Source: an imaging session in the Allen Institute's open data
# An arousal-linked interneuron that pictures switch off

One inhibitory neuron in this mouse's visual cortex burst every few seconds, as the animal twitched, began to lick or was about to widen its pupil. It needed no picture to do so. Yet while a picture was on the screen, it was almost unable to start. Images filled a third of the time during the task, and only 7 of 519 bursts began during one. If the mouse moved in the middle of an image, the burst usually came late, after the screen had returned to grey.

This cell carried the genetic label of a somatostatin (Sst) interneuron. Six other cells with the same label did nearly the reverse: they were quiet on a blank screen and fired to particular pictures. The session holds only eight cells, so it cannot say how common either kind is. It does show, over thousands of flashes, how differently cells of one nominal class can combine vision with the animal's internal state.

## The circuit and the experiment

Other work has established that Sst interneurons in the upper cortical layers collect excitation from nearby pyramidal neurons and return inhibition, largely to dendrites. They respond well to large stimuli. They inhibit, and are inhibited by, interneurons that express vasoactive intestinal peptide (VIP; Millman et al., 2020). In the task used here, VIP cells are the ones known to be suppressed by familiar images and to ramp up when an image is left out (Garrett et al., 2020).

The mouse, a seven-month-old male held by the head over a running wheel, made the calcium indicator GCaMP6f in its Sst cells. Six cells lay 170 µm deep in primary visual cortex (V1), one lay 178 µm deep in the anterolateral area (AL), and one lay 260 µm deep in the anteromedial area (AM). All were imaged together about 11 times a second. Signals are given as percent above resting brightness, with the surrounding glow removed. Resting brightness includes a large background, so the percentages understate the changes, especially in the dimmer V1 cells.

For an hour, one of eight natural images (here A to H) flashed for 0.25 s every 0.75 s. Each image repeated several times and then changed, and licking after a change earned water. Of the scheduled flashes, 4,609 appeared and 195 were omitted. Five minutes of grey screen came before and after the task, and a film ended the session.

The images were very familiar, after 74 earlier sessions. The mouse caught 53 of 106 changes in the first 23 minutes, then gave up and caught 4 of the remaining 210. It ran for only a tenth of the session, slowly, at about 4 cm/s. Its long stretches of stillness made small movements easy to see.

## The AL cell marks brief arousals

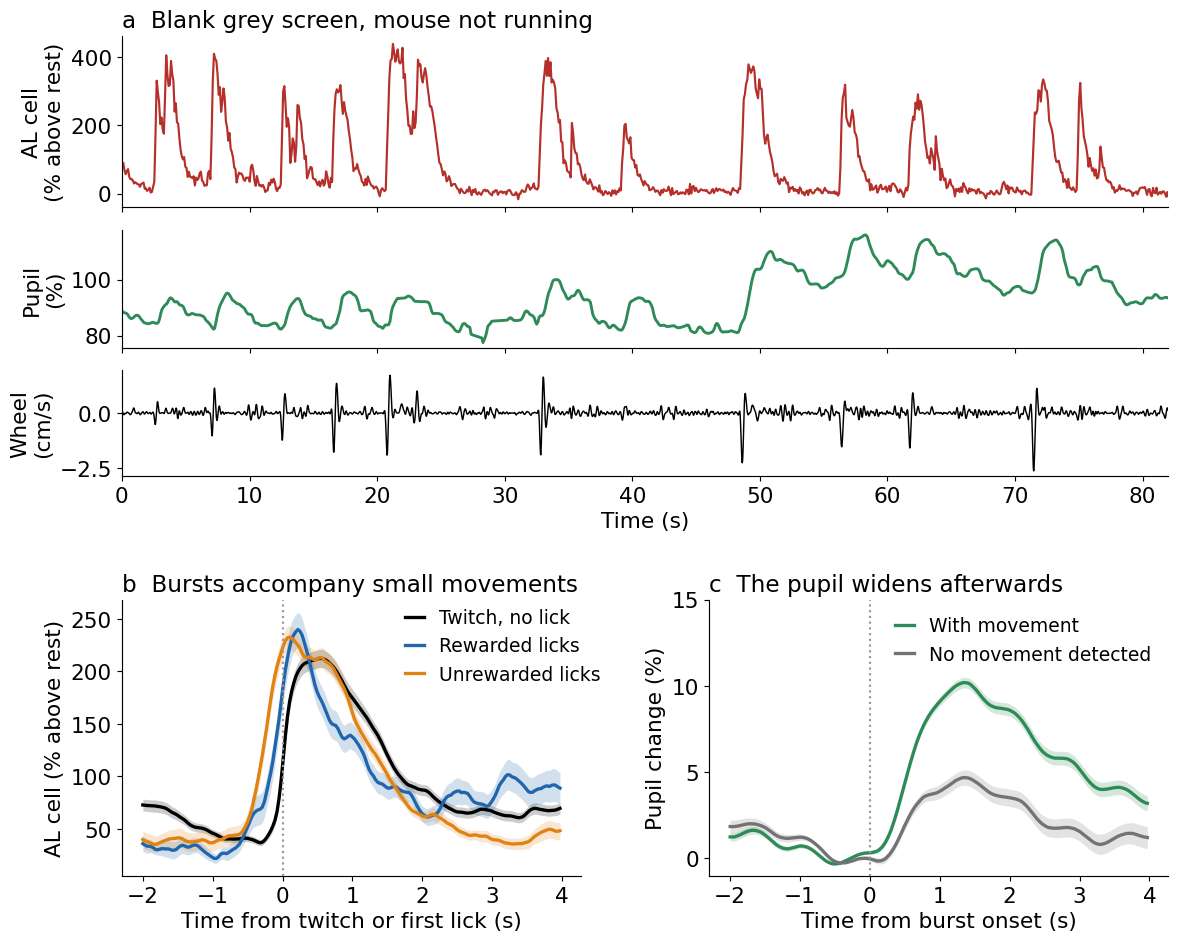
*Figure 1. (a) The AL cell, pupil diameter relative to its session median, and the running wheel before the task. (b) Mean signal around small movements. (c) Mean pupil change around bursts. Bands are standard errors.*

The AL cell produced 628 bursts in 75 minutes, counting as a burst a distinct rise of at least 150% within 0.4 s. The median burst reached about 320% above rest, and the median interval was 5.7 s. The average burst peaked in a quarter of a second and stayed above half height for 1.2 s.

Of 441 brief twitches of the wheel, 68% had a burst within 0.75 s, against 21% by chance. On the opening grey screen the count was 21 of 25, and burst and twitch began together, within one imaging frame. Bursts also accompanied 74% of 144 licking bouts, starting about 0.25 s before the tongue touched the spout. Water added nothing: the signal rose by 152% with rewarded bouts and 170% with unrewarded ones. Running doubled the cell's mean signal.

The pupil followed. It widened after 88% of the 495 bursts that occurred at rest before the film, compared with 44% of arbitrary moments. The mean dilation was 7.6% of its diameter, peaking about 1.4 s after the burst began. On the grey screens, the cell's signal correlated with the rate of dilation at 0.53, while no other cell exceeded about 0.15 in either direction.

The bursts were not a sign of interest in the task. They came 8.3 times a minute while the mouse worked and 9.6 times a minute after it quit. Nor were they a product of tissue motion: the imaged tissue was no less steady during bursts, and the glow around the cell rose only about 3% as much as the cell did. A third of resting bursts had no detectable twitch or lick, and the pupil still widened after them, by 4%. Face and whisker movements, which were not measured, may have accompanied these.

The probable source is an arousal signal that reaches cortex, muscles and iris in parallel. Rapid dilations are known to track activity in noradrenaline axons in cortex, and longer ones to accompany sustained activity in acetylcholine axons (Reimer et al., 2016). Either transmitter, or input from motor areas, could drive this cell. The recording cannot choose among them.

## Every image vetoes the bursts

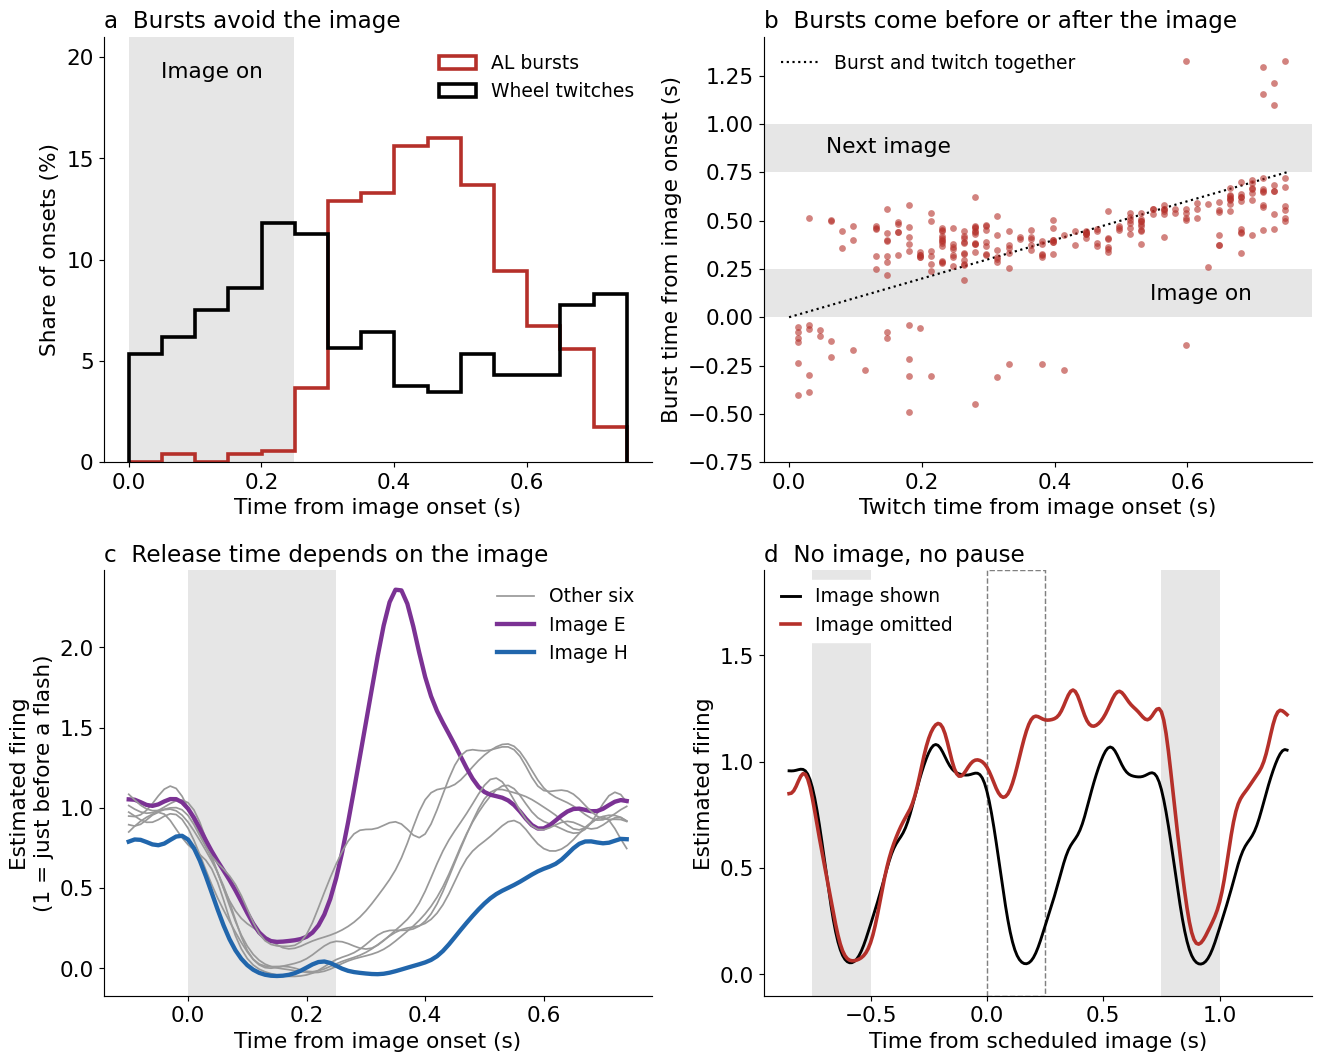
*Figure 2. (a) When bursts and twitches began within the flash cycle. (b) Each dot is a twitch and its nearest burst. (c, d) The AL cell's firing, estimated by allowing for the slow decay of calcium. Grey marks images.*

Only 1.3% of bursts began during an image, where chance predicts 33%. The mouse did not simply hold still for pictures, since 39% of its twitches began during them. The veto held while the mouse worked, after it quit, and while it ran, when none of 76 bursts began during an image.

Images also cut into bursts already under way. When the signal was high as an image arrived, it fell over the next fifth of a second on 98% of 1,284 occasions. When the image was omitted, it fell on 58% of 52. Estimated firing halved about 70 ms after image onset and then sank to roughly a tenth of its earlier level. The exact floor lies between zero and about 30%, depending on how fast calcium is assumed to clear. All eight images suppressed the cell.

Twitches provide a natural test of which input wins. Late in the grey gap, 81% of twitches came with a burst, which typically led the wheel by 0.05 s. During an image, only 56% did. Of those 83 bursts, 24 had started before the image, 3 started during it, and 56 started after it ended. The twitches themselves were the same size in both cases and were followed by the same dilation, 7.6% against 7.8%. The animal's arousal went ahead, and this cell's part in it was postponed or lost.

The veto lifted at a time that depended on the picture. Firing recovered halfway between 0.24 and 0.50 s after image onset, and the eight recovery times agreed between the two halves of the task (correlation 0.96). Image H held the cell down for a quarter of a second after it had vanished. Image E released it at once, into a surge 2.4 times the usual level.

Averaged over all pictures, the cell was about as active during the task as on the blank screens, 96% against 92% above rest. That average hides a threefold range, from about 40% while image H was repeating to about 130% while image E was. Pictures therefore set both when the cell fired and how much.

Fast inhibition from visually driven interneurons, acting against an arousal input that outlasts a flash, would explain most of this. A withdrawal of excitation could look the same. The surge after image E suggests that the cell also receives some excitation when particular pictures disappear.

## An omitted image is mostly a missing veto

When a flash was left out, the AL cell's signal climbed by 60% of its resting brightness, while all six image-driven cells dimmed. This looks like a signal of surprise, but about four-fifths of the extra firing needs no such explanation. Firing carried on through the empty slot instead of pausing (Figure 2d), and calcium accumulated. Eleven bursts began in the 195 empty slots, compared with seven in the 4,609 filled ones. With no full pause at the moment the image was due, the veto evidently requires a real picture and is not produced by the learned rhythm.

Over a whole flash cycle, a full burst was scarcely more likely with an omission than with an ordinary repeat, 13% against 11%, although counting smaller rises widened the gap to 34% against 21%. Late in the omission, estimated firing was about 20% above its level just beforehand (p = 0.06) and a third above the same moment of an ordinary cycle (p = 0.001). This remainder could be a small surprise signal, or simply fuller recovery from the last picture. In passively viewing mice, cortical ramps between stimuli reflect such recovery rather than prediction (Huang et al., 2026).

One faint V1 cell may be a second example. It was active on the opening grey screen, more so during running, and brightened by 3% during omissions. Its signal faded over the session and may be mixed with light from another depth, so it carries little weight.

## Six cells divide up the pictures

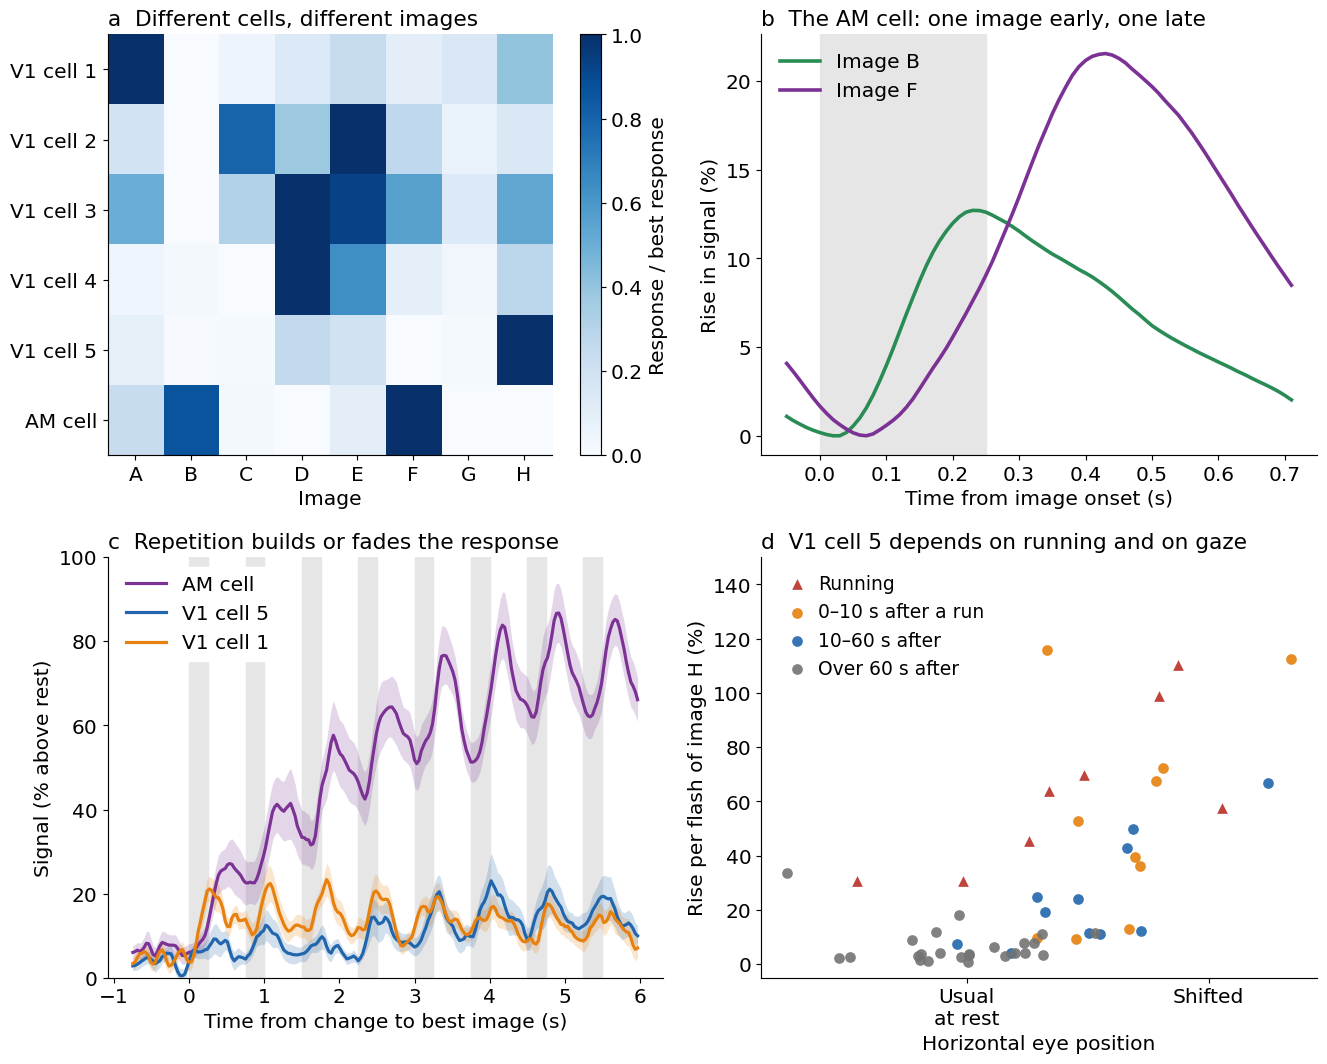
*Figure 3. (a) Image preferences of the six driven cells. (b) The AM cell's two response timings. (c) Responses to repeats, without licking or running. (d) One V1 cell's response against eye position, during and after running; each point is one sequence of flashes.*

The other five V1 cells and the AM cell were nearly silent without a stimulus. On the grey screens, the V1 cells spent less than 0.1% of the time more than 20% above rest, and the AM cell about 1%. The AL cell spent 66% of its time there.

Sst cells are often pictured as a broad blanket of inhibition, but these were selective. Five of the six responded at more than half their maximum to only one or two images, and among them the six had five different favourites. Image B excited none of the five V1 cells but was one of the AM cell's two best. Preferences held between the two halves of the task, with correlations of 0.83 to 0.97. From these six cells alone, the image on the screen could be identified on 53% of flashes, where guessing gives 12.5%. Activity built up over repeats helped, since the first flash of a new image was identified only 31% of the time.

The V1 cells reached half their rise 0.13 to 0.20 s after their best image appeared. The AM cell, although in a higher area, was just as quick for image B, at 0.13 s. For image F it took 0.28 s and peaked well after the picture had gone. In this cell, timing depended on the picture by more than the whole spread among the V1 cells.

The V1 cells also fluctuated together from flash to flash, with correlations of 0.08 to 0.34 once the image was accounted for. They shared essentially nothing with the AM cell (−0.06 to 0.02). Each probably draws on a limited pool of nearby pyramidal neurons and inherits its preferences, which may reflect where features fall in the picture as much as what they are.

## Repetition strengthens some cells and weakens another

A changed image is the event that earns water, but only one of these cells clearly favoured it. In sequences without licking or running, V1 cell 5 was 2.1 times as active on the fifth to tenth flashes of its favourite image as on the first. The AM cell was 2.2 times as active. V1 cell 1 went the other way and fell to about half. These figures allow for calcium left over from earlier flashes, and each rests on 21 to 24 sequences (p about 0.02 or less). The other three cells showed no dependable change.

Slow calcium clearance could account for part of both increases. The AM cell's growth lay in a rising plateau rather than in larger steps per flash, and it shrank to 1.5 times when sequences with licking and running were included.

Other work also finds both directions in V1 Sst cells: during a sustained high-contrast stimulus, 68% weakened and 32% strengthened (Heintz et al., 2022). A plausible mechanism is a contest between adaptation in the pyramidal neurons and facilitation at their synapses onto Sst cells. A cell that strengthens would inhibit its targets most for a picture that has stayed the same, which could help a change stand out. That role remains a guess. No cell's early response to a change reliably separated the changes the mouse caught from those it missed.

## Running and gaze both shape one cell's response

V1 cell 5 barely responded to its favourite image when the mouse had not run for over a minute, rising 5% per flash. During running it rose 64%, about twelve times as much. The contrast appeared both while the mouse worked (79% against 6%) and after it quit (51% against 5%). Running on a grey screen did not excite this cell, so the running state amplified a visual response without supplying one.

Gaze explains part of the boost. The eye shifted sideways during runs, and the response varied with eye position even at rest (correlation 0.63 over 40 sequences; Figure 3d). At similar eye positions, running still raised the response five- to eightfold.

Responses also stayed high after a run, averaging 53% in the first 10 s, 30% at 10 to 30 s, and 21% at 30 to 60 s. But the eye took about a minute to drift back, and once its position was allowed for, no dependable boost remained beyond the first 10 s. The slow decline may simply reflect a favoured part of the picture sliding out of the cell's receptive field.

The running effect was not general. V1 cell 3 responded nearly five times as strongly during running, in only four sequences, and the other four driven cells, also sampled over few runs, showed no dependable increase. Running is known to enhance Sst responses to large stimuli (Dipoppa et al., 2018). Stronger drive from pyramidal neurons, or a neuromodulator acting on the cell itself, could produce the gain seen here.

## A film drives four cells harder and quiets the AL cell for longer

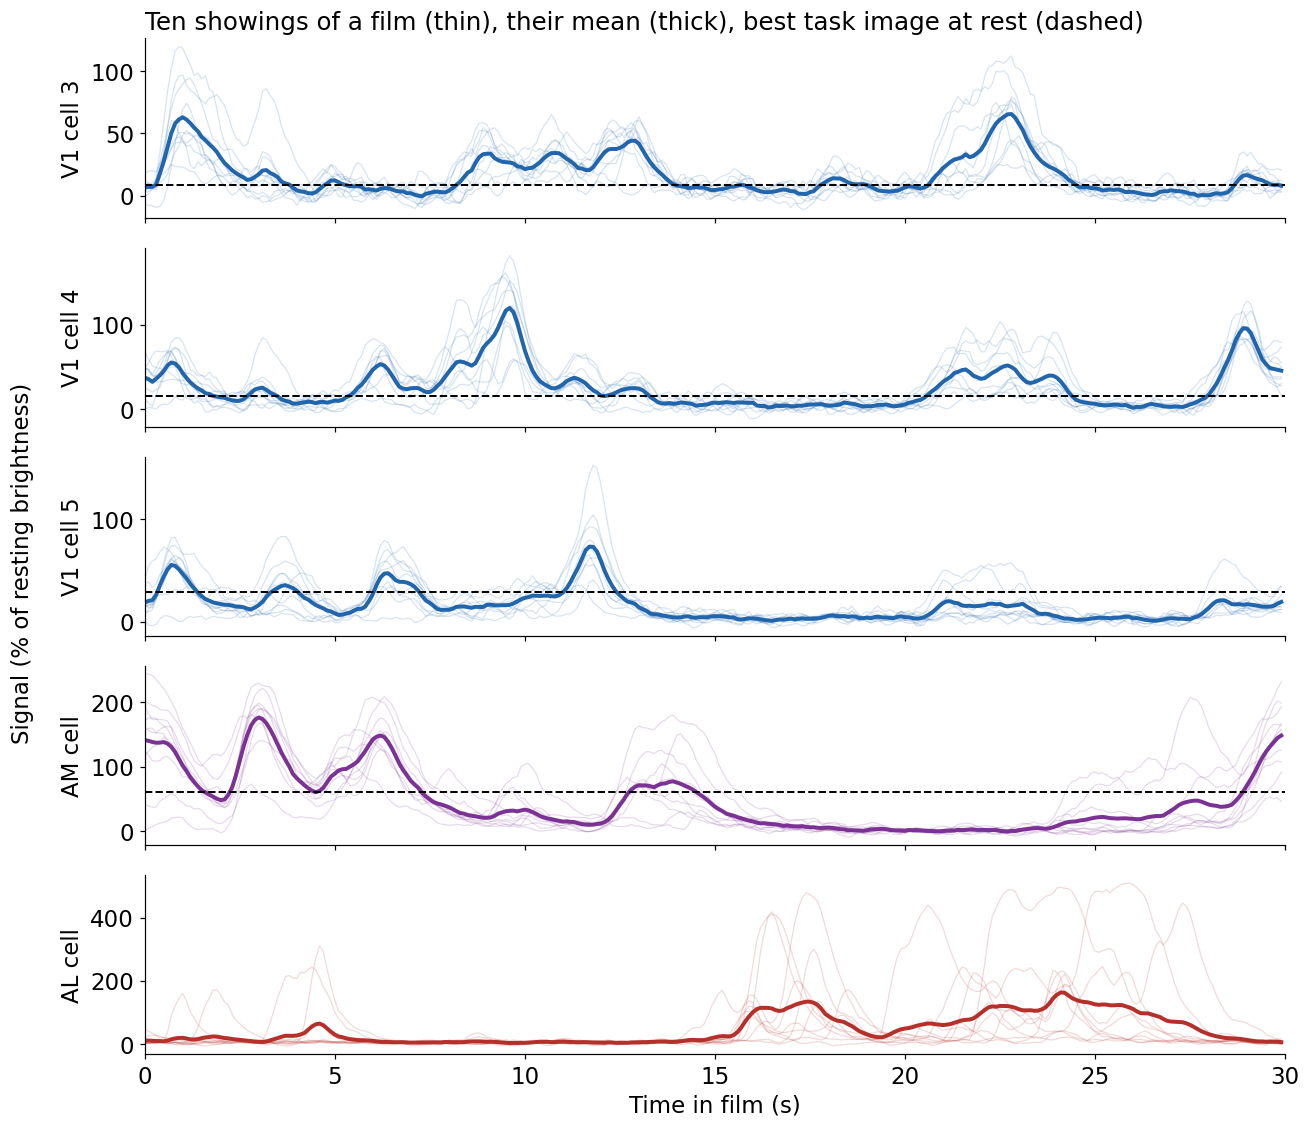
*Figure 4. The four cells most strongly driven by a 30-second film, and the AL cell. Dashed lines mark each driven cell's peak response to its best task image when the mouse was not running.*

The flashed images used only a small part of some cells' range. With the mouse at rest, the film drove three V1 cells and the AM cell to peaks about 2.5 to 7 times those evoked by their best task image. Each had its own moments, which recurred across showings (correlations of 0.88 to 0.97 between alternate showings). The remaining two driven cells gained little or nothing. Motion, longer stimulation and lesser familiarity could all contribute to the difference. So could brightness, since stray screen light in the recording suggests that the film was brighter than the task.

The AL cell's mean signal fell to less than half its level on the preceding grey screen. It averaged 12% in the first half of the clip and 78% in the second, and the second half was higher in all ten showings. The AM cell did the opposite, averaging 71% and then 21%. The veto therefore seems able to last many seconds, and to depend on the content of the scene. This evidence is weaker than that from the flashes, because the pupil was a fifth smaller during the film and the AL recording was less stable. The opposition was also incomplete: some V1 cells were active late in the clip, alongside the AL cell.

## What kind of cell is it?

In this mouse, Sst-labelled cells followed the animal's state in two ways. In one or two V1 cells, running amplified the response to a picture. The AL cell was active with movement and arousal even on a blank screen, and pictures blocked it. Whatever that cell inhibits would receive the inhibition when the animal stirs and visual drive is weak.

Its behaviour resembles that of VIP cells, and also that of the Sncg class of interneurons, which are active during running and suppressed by visual stimuli (Bugeon et al., 2022). The same study found that Sst subtypes differ in the brain states they prefer, so this could be an unusual true Sst cell. It could also be mislabelled. The mouse line used here marks some fast-spiking parvalbumin cells, which make up 6 to 10% of labelled cells in most areas and layers examined, though only 2 to 3% in the upper layers of V1 (Hu et al., 2013).

Nothing here shows that the cell inhibits other Sst cells, as a VIP cell would. After its bursts, five of the six image-driven cells were slightly more active, by 2 to 5%, although they lay in other areas. And with one cell recorded in AL, its behaviour cannot be credited to that area. My guess is that it belongs to a minority type that receives strong arousal input and is held down by its visually driven neighbours. If so, silencing those neighbours should let it burst straight through a picture.

